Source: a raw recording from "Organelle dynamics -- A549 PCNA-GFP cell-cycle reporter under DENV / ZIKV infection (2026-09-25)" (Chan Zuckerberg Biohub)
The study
Live A549 human lung adenocarcinoma cells, endogenously tagged with PCNA-GFP, were left uninfected (well C2) or infected at MOI 5 with dengue (C3) or Zika virus (C4), 33 fields per condition. They were imaged in 3D on the mantis correlative label-free and light-sheet microscope. The collection pairs organelle or cell-cycle markers with label-free imaging during infection.

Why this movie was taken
It is one field of the uninfected control, the reference for the infected wells; it was not chosen for what it shows. Left: fluorescence, white = PCNA-GFP, a reporter of DNA replication foci (S phase). Right: label-free phase of the same field, one plane. 0.227 µm per pixel; 91 frames, 30 min apart, 3 h to 48 h after the other wells were infected. Phase was not recorded in frames 21 and 43. Fluorescence is a projection that may not span the cells' whole depth, is reduced in size and shown with gamma 0.55 at fixed contrast; the brightest parts can saturate. Bleaching, drift and focus were not corrected. Fields of one well may overlap. Virtual-stain channels are not shown.

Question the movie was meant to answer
Without virus, how do PCNA-GFP level and pattern, cell division, cell number and cell shape behave over 45 h?

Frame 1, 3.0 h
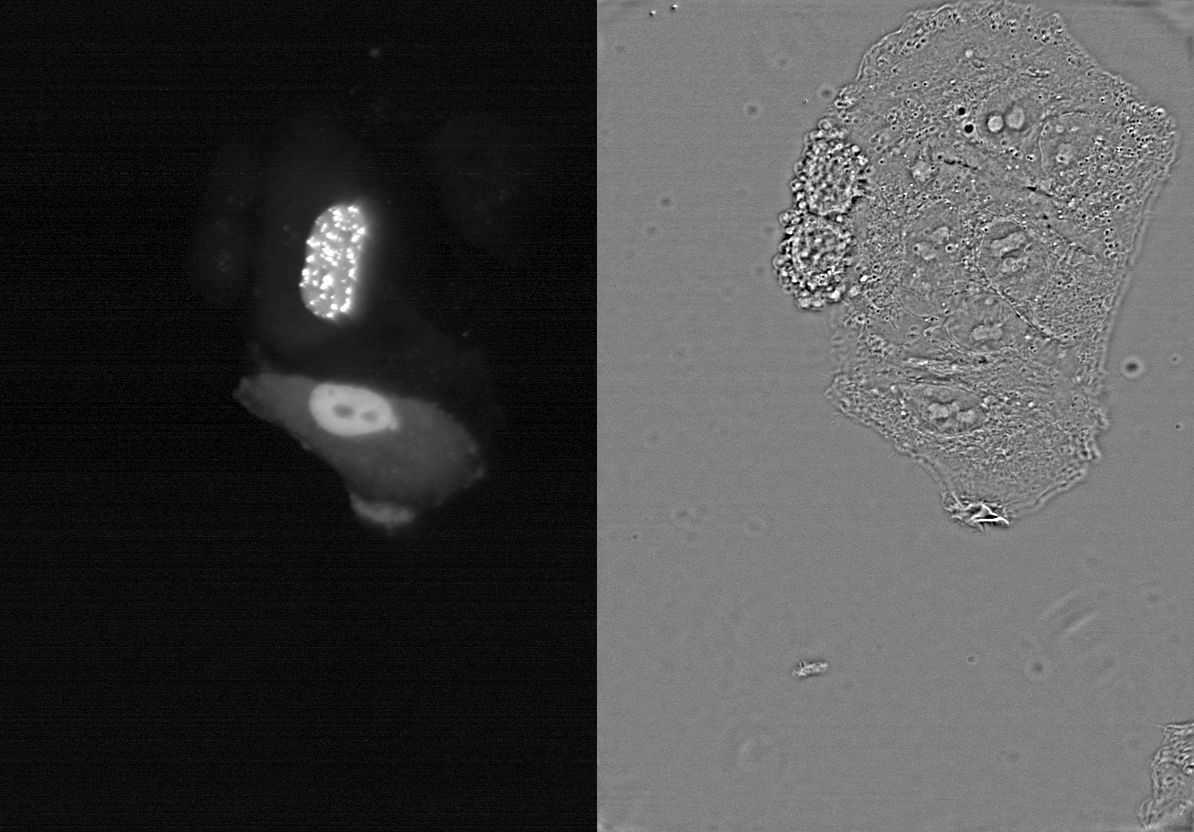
This is a small epithelial island of uninfected A549 lung adenocarcinoma cells, with about half a dozen or more flat cells joined along thin borders and free space around them to spread and divide into. PCNA is the sliding clamp that holds DNA polymerases on the template. It is known to be diffuse in the nucleus in G1 and G2, and to gather at replication sites in S phase: many fine foci early, then fewer, coarser ones as heterochromatin is copied. Following PCNA-GFP therefore shows each cell's progress toward division, the baseline against which dengue or Zika effects can be judged.

Two neighbours are at different cycle stages. The upper nucleus is in S phase, probably mid to late, since PCNA has collected in large, bright clusters. The lower cell is not visibly replicating: its PCNA is even through the nucleus, leaves the nucleoli empty and extends faintly into the cytoplasm. One frame cannot separate G1 from G2. This cell also raises a thick, folded ruffle at its free edge. Most other cells have nuclei and nucleoli in phase but little GFP, so reporter level varies widely and darkness cannot be read as cell-cycle exit.

Two rounded, blebbed cells at the island's margin could be a newly divided pair or dying cells; later frames should decide.

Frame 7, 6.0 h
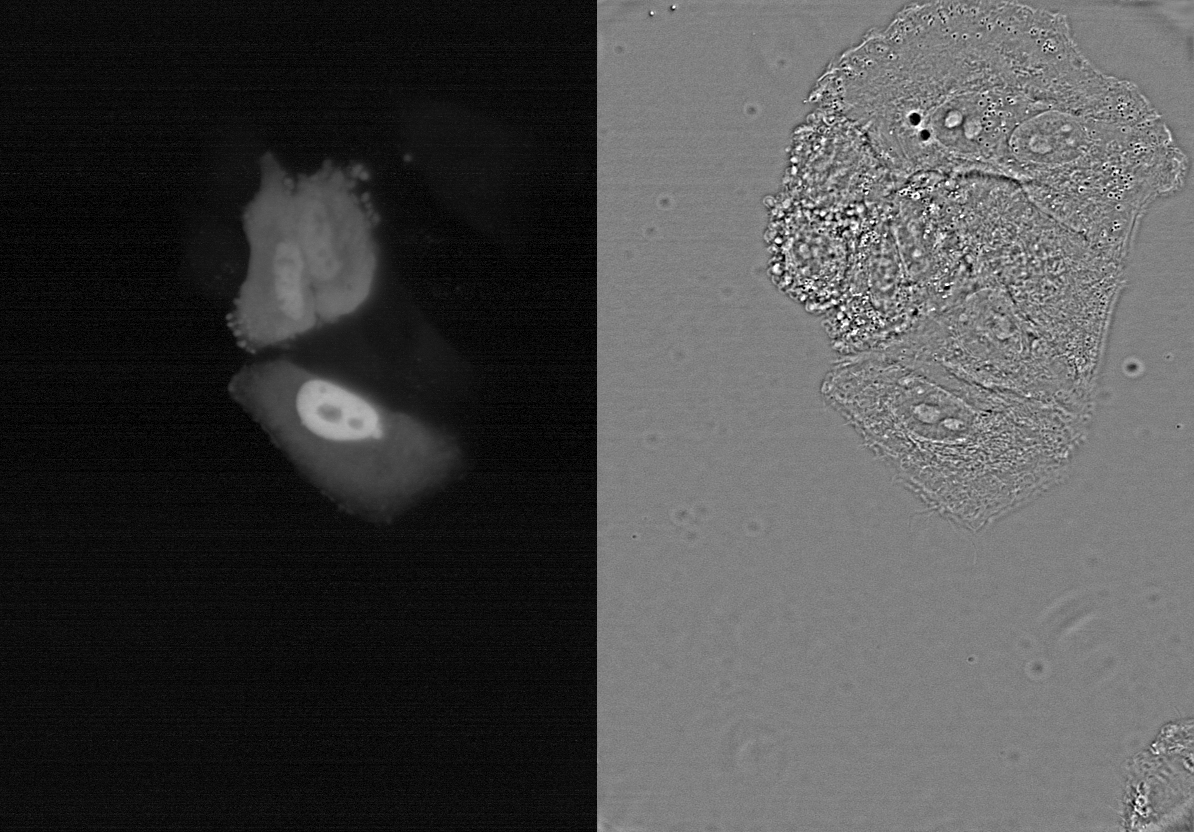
The upper cell finished copying its DNA and divided. Its PCNA clusters had almost all dispersed by 3.5 h as clamps came off completed replication sites, so the first frame caught the end of S phase. PCNA then stayed evenly nuclear until 4.5 h, giving a short G2 of roughly 1 to 2 h. By 5.0 h the cell had rounded up and PCNA filled it, because the nuclear envelope had broken down; the dimming is mostly dilution into the cytoplasm, not necessarily destruction. Two daughters were separate by 5.5 h and by 6.0 h are respreading with blebbed edges. Their nuclei stand out only faintly, so the envelopes have probably re-formed and PCNA import is just beginning.

The marginal pair has also flattened, favouring recent division over death. The lower cell stays free of foci, and its nuclear PCNA holds steady at roughly five times the nearby cytoplasmic level, while its ruffle extended, shifted and withdrew: edge exploration without lasting advance.

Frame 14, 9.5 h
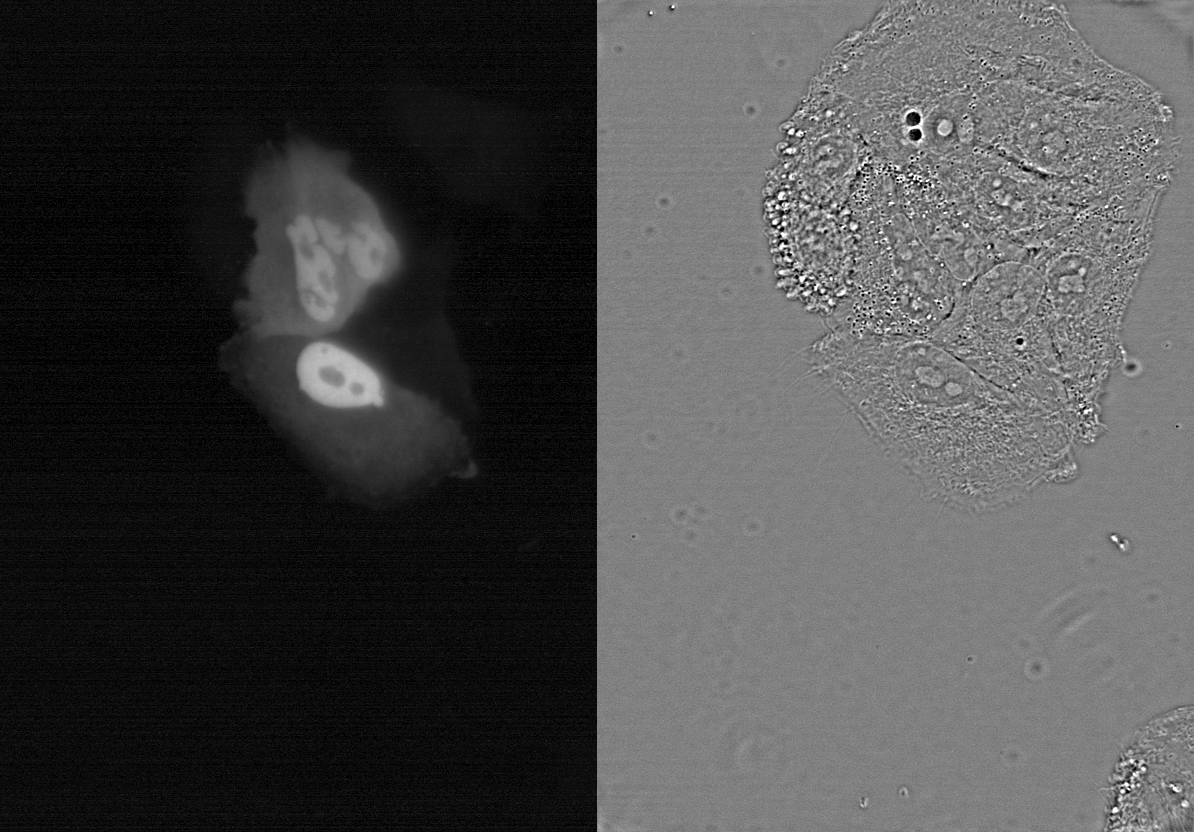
The two PCNA-GFP daughters have rebuilt working nuclei and are now in early G1. From 6.5 to 8.0 h PCNA rose further above the cytoplasm in both, with nucleoli as dark gaps, so import through re-formed envelopes, suggested earlier, is now well supported. PCNA is still much less nuclear than in the lower cell and forms no replication foci. Their nuclei have become lobed, which could reflect uneven envelope assembly, a segregation error or squeezing between neighbours.

A GFP-poor neighbour divided too: it lost its clear nucleoli by 6.0 h, was pinched between two bodies and trailing retraction fibres at 6.5 h, and two nuclei now lie in flat cells there.

The lower cell has gone 6.5 h without foci or mitosis, far longer than the upper cell's G2, so G1 is likelier, though a long G2 remains possible.

The daughters lost most blebs within about 2 h. Of the marginal pair, one cell has spread and now shows a nucleolated nucleus with few beads, as expected after division; its partner stays beaded, so stress or another cause remains possible for that cell.

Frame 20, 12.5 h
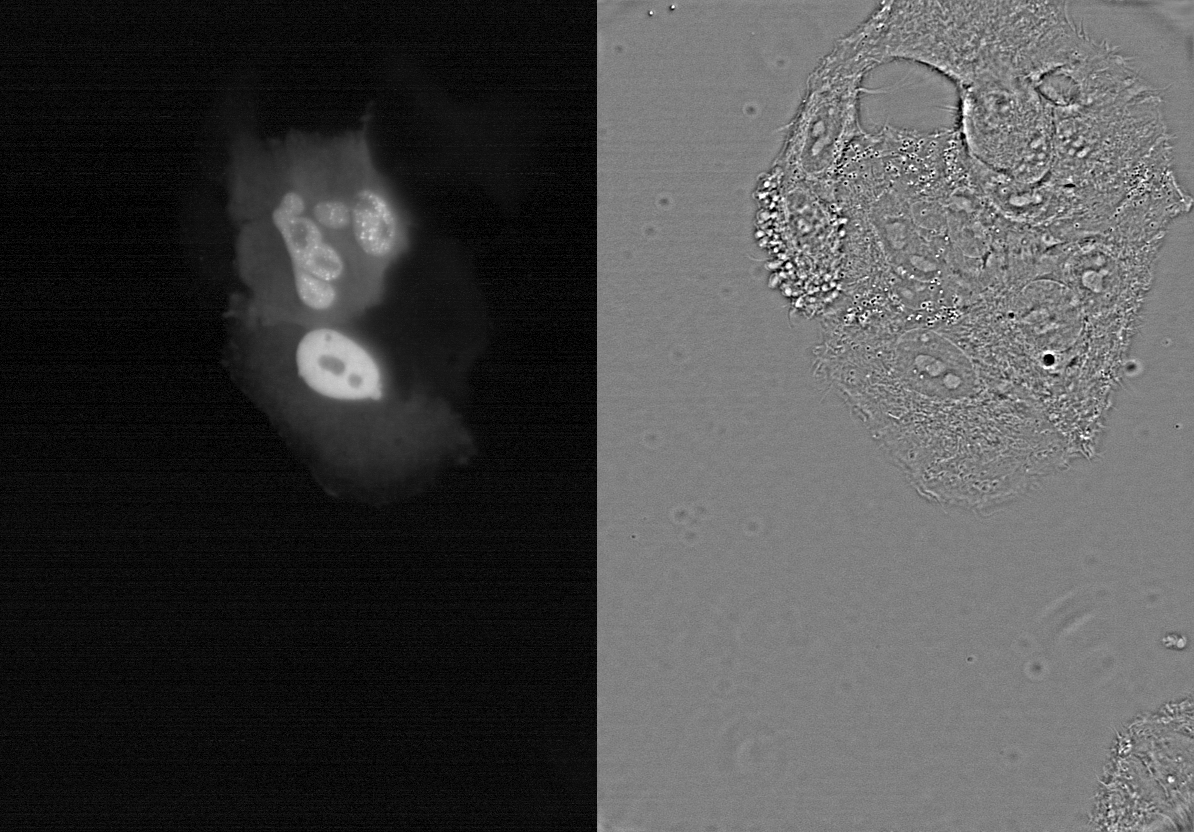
The two PCNA-GFP daughters have left G1 and begun S phase, about 6 to 7 h after separating. PCNA stayed even in their nuclei until about 11.5 h; bright foci were clear in one daughter at 12.0 h and in its sister by 12.5 h, as clamps loaded at active replication sites. The small nuclear body between them now looks separate, more like a micronucleus than the lobe described earlier. It forms foci too, so it imports PCNA and is probably copying its DNA, although a segregation error remains only one explanation for it.

A GFP-poor neighbour rounded up at 11.5 h and had probably divided by 12.0 h, when two faint, adjoining bodies appeared. The broad cell beside it had lost its two large nucleoli by 11.5 h and at 12.0 h was a sphere on long retraction fibres with a dense band inside, so a second mitosis is likely. Its withdrawal opened a gap in the sheet. By 12.5 h both are flattening, but the gap remains, enclosed by smooth, probably tensed edges.

The lower cell still shows neither foci nor mitosis after 9.5 h, consistent with prolonged G1, or with arrest in G1 or G2.

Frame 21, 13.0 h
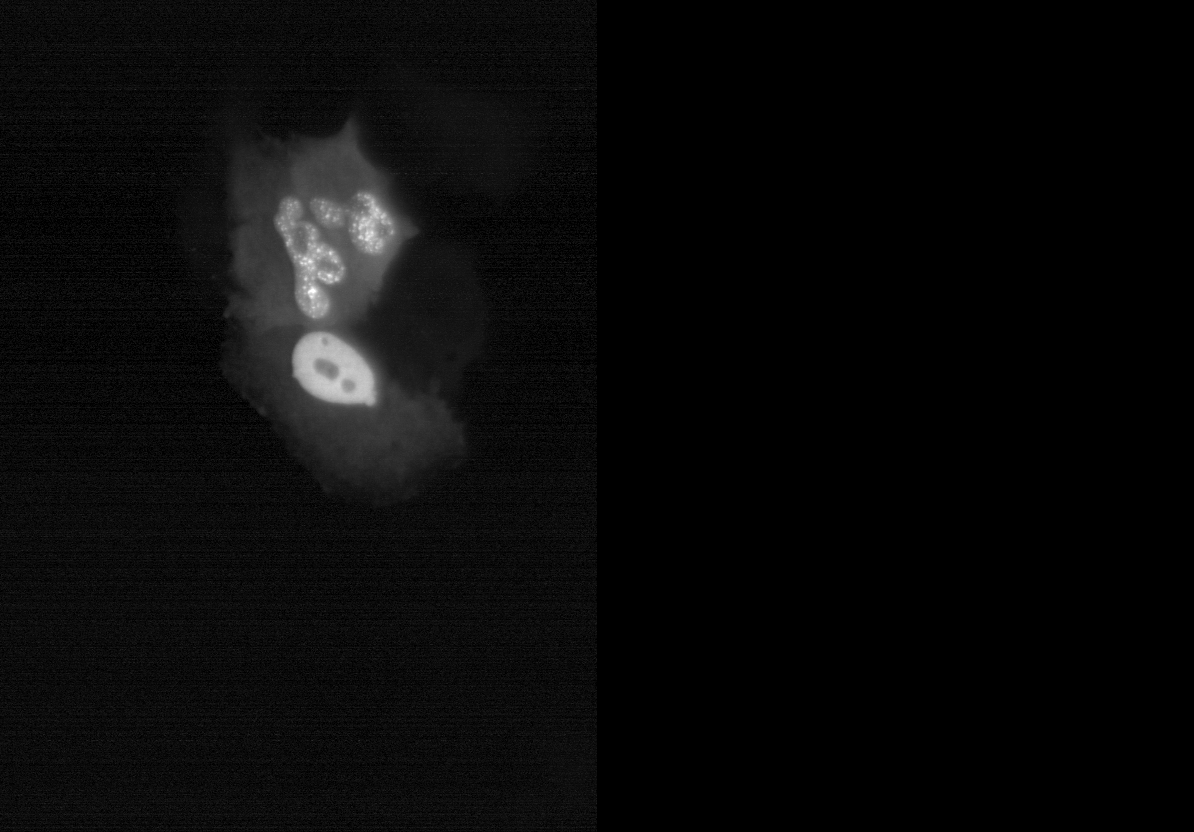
Both daughters are moving further into S phase together, as more PCNA is retained at replication sites. In half an hour their foci have become brighter, more numerous and more distinct from the nucleoplasm, with one especially bright cluster in a lobe of the long nucleus. Sharper focus could contribute, but the neighbouring lower nucleus looks nearly unchanged, so clamp loading is the likelier main cause. Such close timing is expected of sisters that inherit similar levels of cell-cycle regulators.

The small nuclear body is also gaining foci, so its S phase keeps pace. It now lies nearer one daughter's nucleus and may touch it, which weakens the micronucleus reading: it could be a lobe joined by a thin bridge. That daughter has also drawn out pointed corners with concave edges between them, suggesting tension between anchored sites.

The lower cell remains evenly nuclear for PCNA after 10 h. Phase was not recorded, so the gap and GFP-poor cells cannot be followed here.

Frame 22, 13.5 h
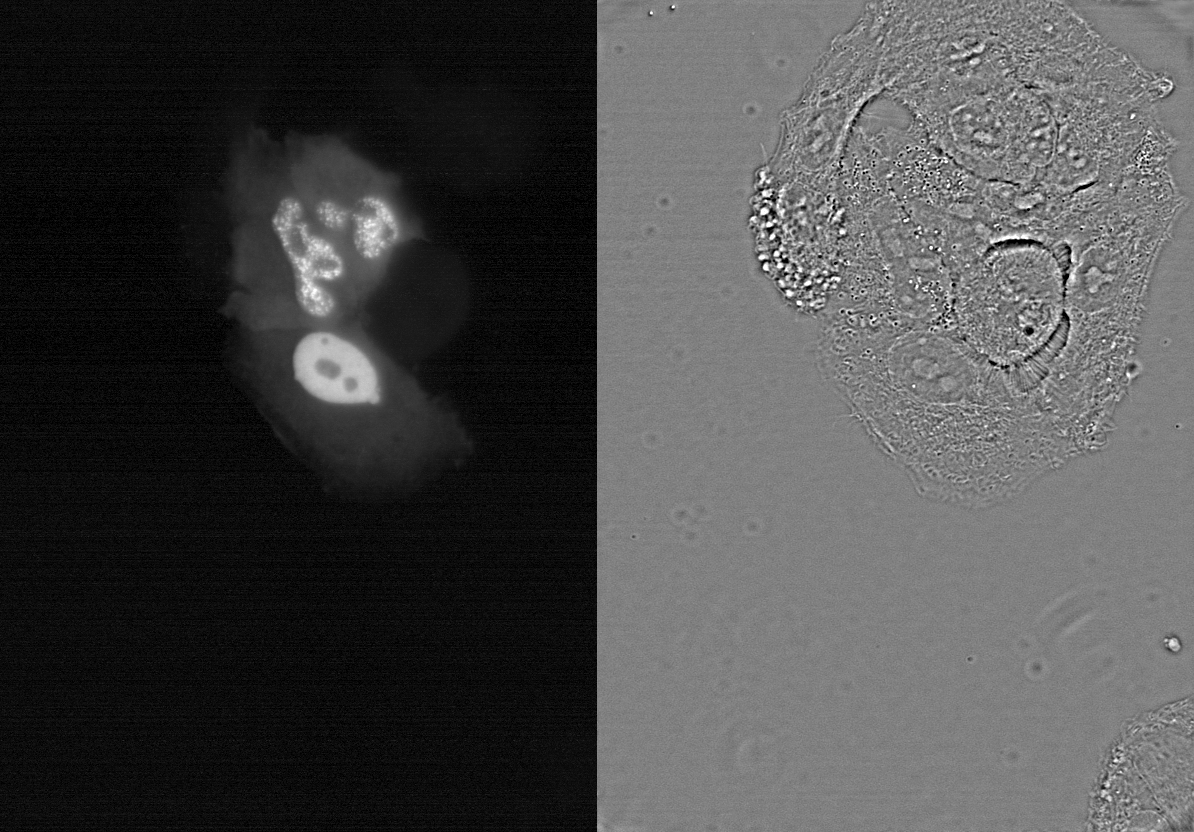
A GFP-poor cell beside the two daughters is pulling in its margins and becoming rounder, probably to divide. At 13.0 h its faint cytoplasm reached down beside the lower cell; now it is a compact disc with a thick, sharp border in phase, and radial retraction fibres lie where it withdrew. Cortical actomyosin tension probably drives this. The smooth nuclear outline and clear nucleolus it had at 12.5 h have gone, leaving irregular clumps beside a vacuole, so early mitosis is likelier than simple contraction, although rounding is incomplete and chromosomes are not marked in this cell. A smooth cell-free gap persists elsewhere in the sheet.

Both daughters continue S phase, with abundant PCNA foci that now look denser and partly joined into chains. The small nuclear body also keeps its foci but now looks rounder and separate again, so the contact at 13.0 h does not rule out a micronucleus. The adjacent daughter has withdrawn its pointed upper corner, suggesting that an anchorage released.

The lower nucleus still has no foci after 10.5 h, and its small polar bulge persists.

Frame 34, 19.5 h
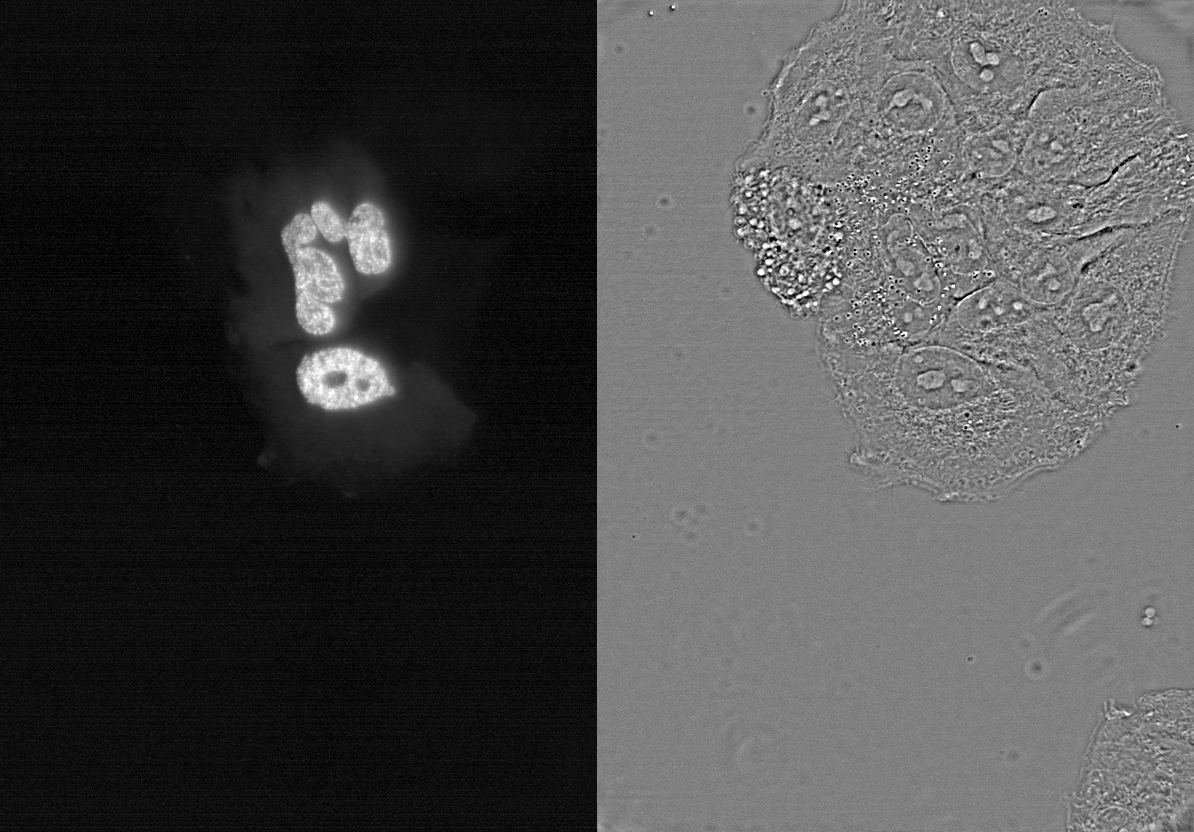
The lower cell has entered S phase, so its long focus-free period was G1: it lasted at least 12 h here, and my earlier alternatives of a long G2 or a lasting arrest no longer fit. Its PCNA was still even at 15.0 h, became granular by 15.5 h and formed dense, bright foci by 16.0 h as clamps loaded at replication sites. The nuclear signal rose by about a fifth as they formed; gathering of clamps may explain much of this, with new PCNA synthesis also possible.

The daughters are still replicating, now more than 7 h into S phase. Their nuclei have grown fuller and their cytoplasm has dimmed, suggesting further import. The small nuclear body enlarged with them; a thin link to one daughter's nucleus around 14.5 to 16.5 h favours a tethered lobe over a free micronucleus.

The compact GFP-poor cell did divide: it was two beaded bodies at 14.0 h, and by 17.0 h two nuclei, each with fresh small nucleoli, lay where there had been one. Neighbours closed the gap by about 16 h, restoring the sheet, while the beaded marginal cell remains attached.

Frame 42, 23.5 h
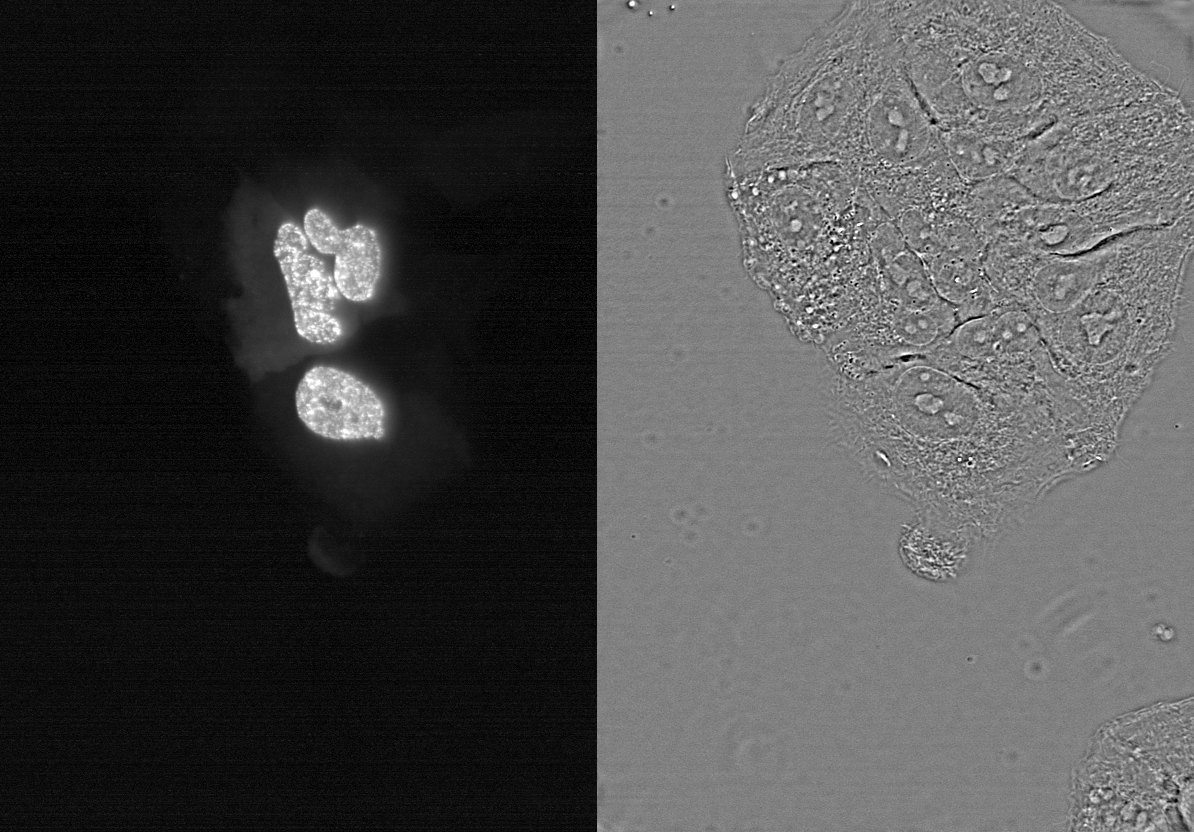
The two PCNA-GFP daughters are still in S phase, about 11 h after it began, but their replication programmes are drifting apart. The long nucleus kept mostly fine foci until about 22 h; by 23.0 to 23.5 h it had fewer, larger clusters against darker nucleoplasm, as expected when replication shifts toward later-copied heterochromatin. Its sister remains finer-grained, with many foci along its rim, suggesting mid S. The small body pressed against this sister with a neck-like contact from about 20 to 22 h, further favouring a tethered lobe.

The lower cell also continues replicating. Its free edge advanced into a tapering tongue and twice raised a swollen lobe, at 22.0 h and, elsewhere, at 23.5 h. The lobe carries faint PCNA, so it is cytoplasm, probably a thick ruffle or large bleb.

The beaded marginal cell flattened from about 21 h, losing many beads and exposing a nucleolated nucleus, which argues against death. In the neighbouring island, a cell rounded at 21.5 to 22.0 h then flattened, possibly a division.

